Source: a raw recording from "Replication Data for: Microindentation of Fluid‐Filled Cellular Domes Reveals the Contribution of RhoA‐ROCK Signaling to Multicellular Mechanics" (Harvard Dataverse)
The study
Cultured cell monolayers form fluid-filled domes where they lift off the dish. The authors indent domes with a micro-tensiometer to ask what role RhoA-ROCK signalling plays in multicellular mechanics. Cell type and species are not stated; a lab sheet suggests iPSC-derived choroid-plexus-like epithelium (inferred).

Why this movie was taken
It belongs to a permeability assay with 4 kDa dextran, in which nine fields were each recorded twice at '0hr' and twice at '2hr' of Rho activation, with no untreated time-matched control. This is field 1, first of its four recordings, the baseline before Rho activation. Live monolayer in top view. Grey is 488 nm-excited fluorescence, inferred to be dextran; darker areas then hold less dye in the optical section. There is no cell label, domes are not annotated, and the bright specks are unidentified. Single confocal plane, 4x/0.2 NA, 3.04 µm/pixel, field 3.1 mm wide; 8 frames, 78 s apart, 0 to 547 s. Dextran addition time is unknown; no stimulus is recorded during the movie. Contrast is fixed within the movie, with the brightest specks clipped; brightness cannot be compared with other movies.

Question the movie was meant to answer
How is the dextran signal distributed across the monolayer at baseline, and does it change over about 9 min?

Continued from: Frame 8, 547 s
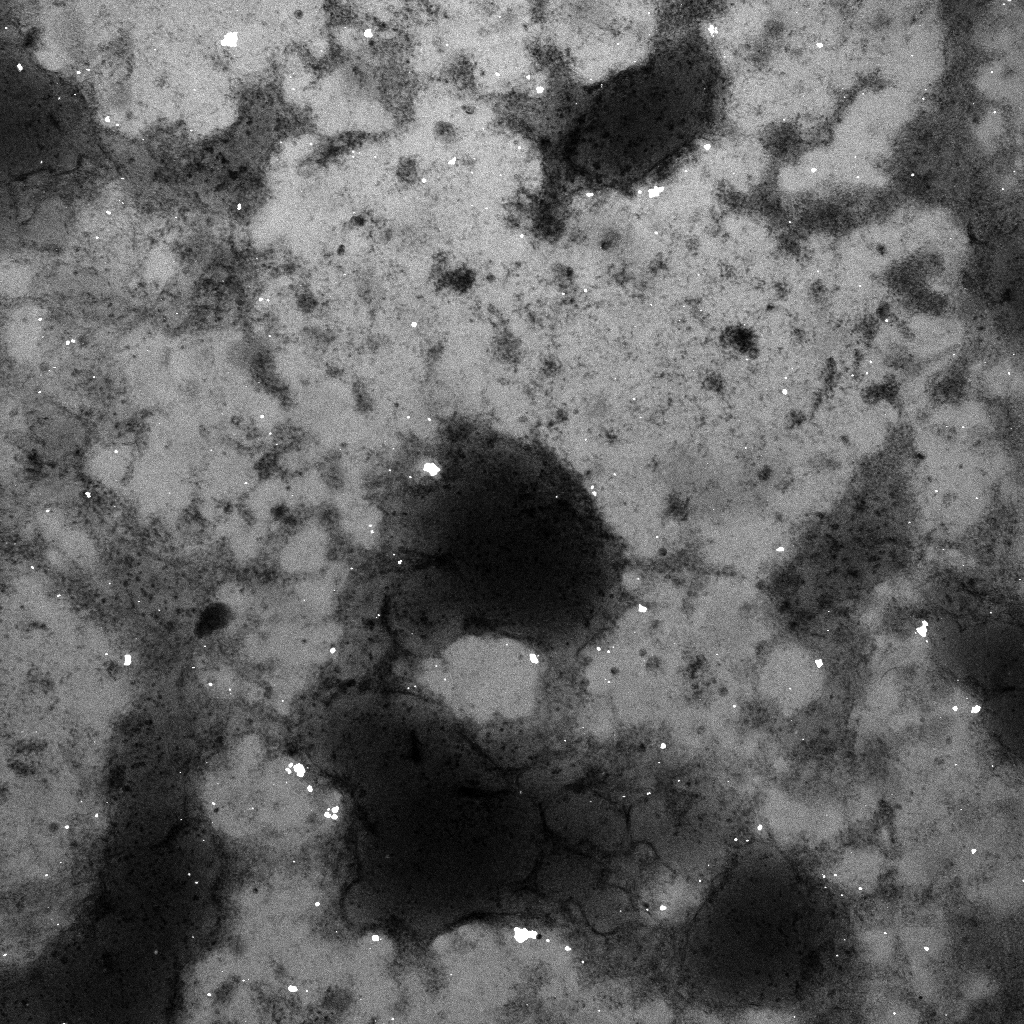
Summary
This living cell monolayer, possibly choroid-plexus-like epithelium, divides its surroundings into compartments that differ in dye content. In epithelia generally, tight junctions restrict passage between cells, while ion transport draws water that can lift the sheet into domes (PMC10690596). Dextran entering dome fluid would report junctional leak; RhoA-ROCK contractility, not yet activated here, could alter it (in gut epithelium, PMC7278945).

At 0 s, dye-rich areas, probably open bath, surround several dye-poor territories roughly 0.3 to 0.9 mm in longest dimension. From 78 s, specks drift at uneven speeds, the fastest at several µm/s, so the bath is moving over the sheet. One large aggregate, if followed correctly, entered by 234 s, sped up to roughly 6 µm/s by 391 s, then slowed to about 2 µm/s by 547 s. The aggregate beside the central territory moved mainly in the first 4 min; the one beneath the lower territory slid 80-95 µm in each of the intervals ending at 234 and 313 s. Both then nearly stopped, probably caught on cells. The territories' margins and fine dark lines showed no clear change through 547 s, while the dye signal rose about 12% overall.

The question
Dextran signal is patchy at baseline: high over broad areas, intermediate over grainy tissue and low in large, mostly rounded territories. The pattern persists, but its level does not: the signal rises in most intervals, with a brief 2% dip at 391 s, ending about 5% higher at one side of the field and 22% higher at the other. Three other baseline fields recorded over the same 9 min rose only 3-6% overall, so part of the rise may be shared instrument drift; the extra graded part could be dye still mixing through the bath or uneven optical drift. The dark territories rose nearly in proportion to their surroundings: the central core stayed at about 10% of nearby bath and the lower core at about 9%, leaving net filling below about 1% of the bath level. Free 4 kDa dextran could diffuse about 0.4 mm in that time (from its diffusion coefficient in water; PMC3821608), so the dark interiors are unlikely to be freely open. The movie therefore answers distribution and stability well, but permeability only partly. Sealed domes and solid mounds remain indistinguishable in one plane, and slow leakage, or entry before recording, remains possible. The effect of Rho is not tested here.

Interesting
1. Dark territories are shaded unevenly: the central one is darkest toward one side and grades outward. A sloping dome or mound cut by a thick optical section could cause this, as could partial dye entry. The gradient stayed put and the interior signal followed the local bath, rising about 25% where the bath rose most and 11% where it rose least. That favours geometry and light from overlying bath, with moderate confidence. Confocal z-stacks with a membrane label, plus a dextran time course from addition, would separate these.

2. Fine dark lines enclose small lobes of intermediate signal beside the lower territory. They may be folds or tissue walls between adjoining small domes; their stability argues against rapid remodelling, but their identity is uncertain. Actin and ZO-1 staining, or bleaching dye in one lobe and watching for refilling from its neighbours, would test this.

3. Aggregates lodged at territory edges while others drifted past. Adhesion to the cell surface or trapping in grooves could explain this; arrest is clear, its cause is not. Adding coated and inert beads and tracking them in three dimensions would test it. Imaging cilia and comparing bead flow over fixed cells would test whether beating contributes to the drift.

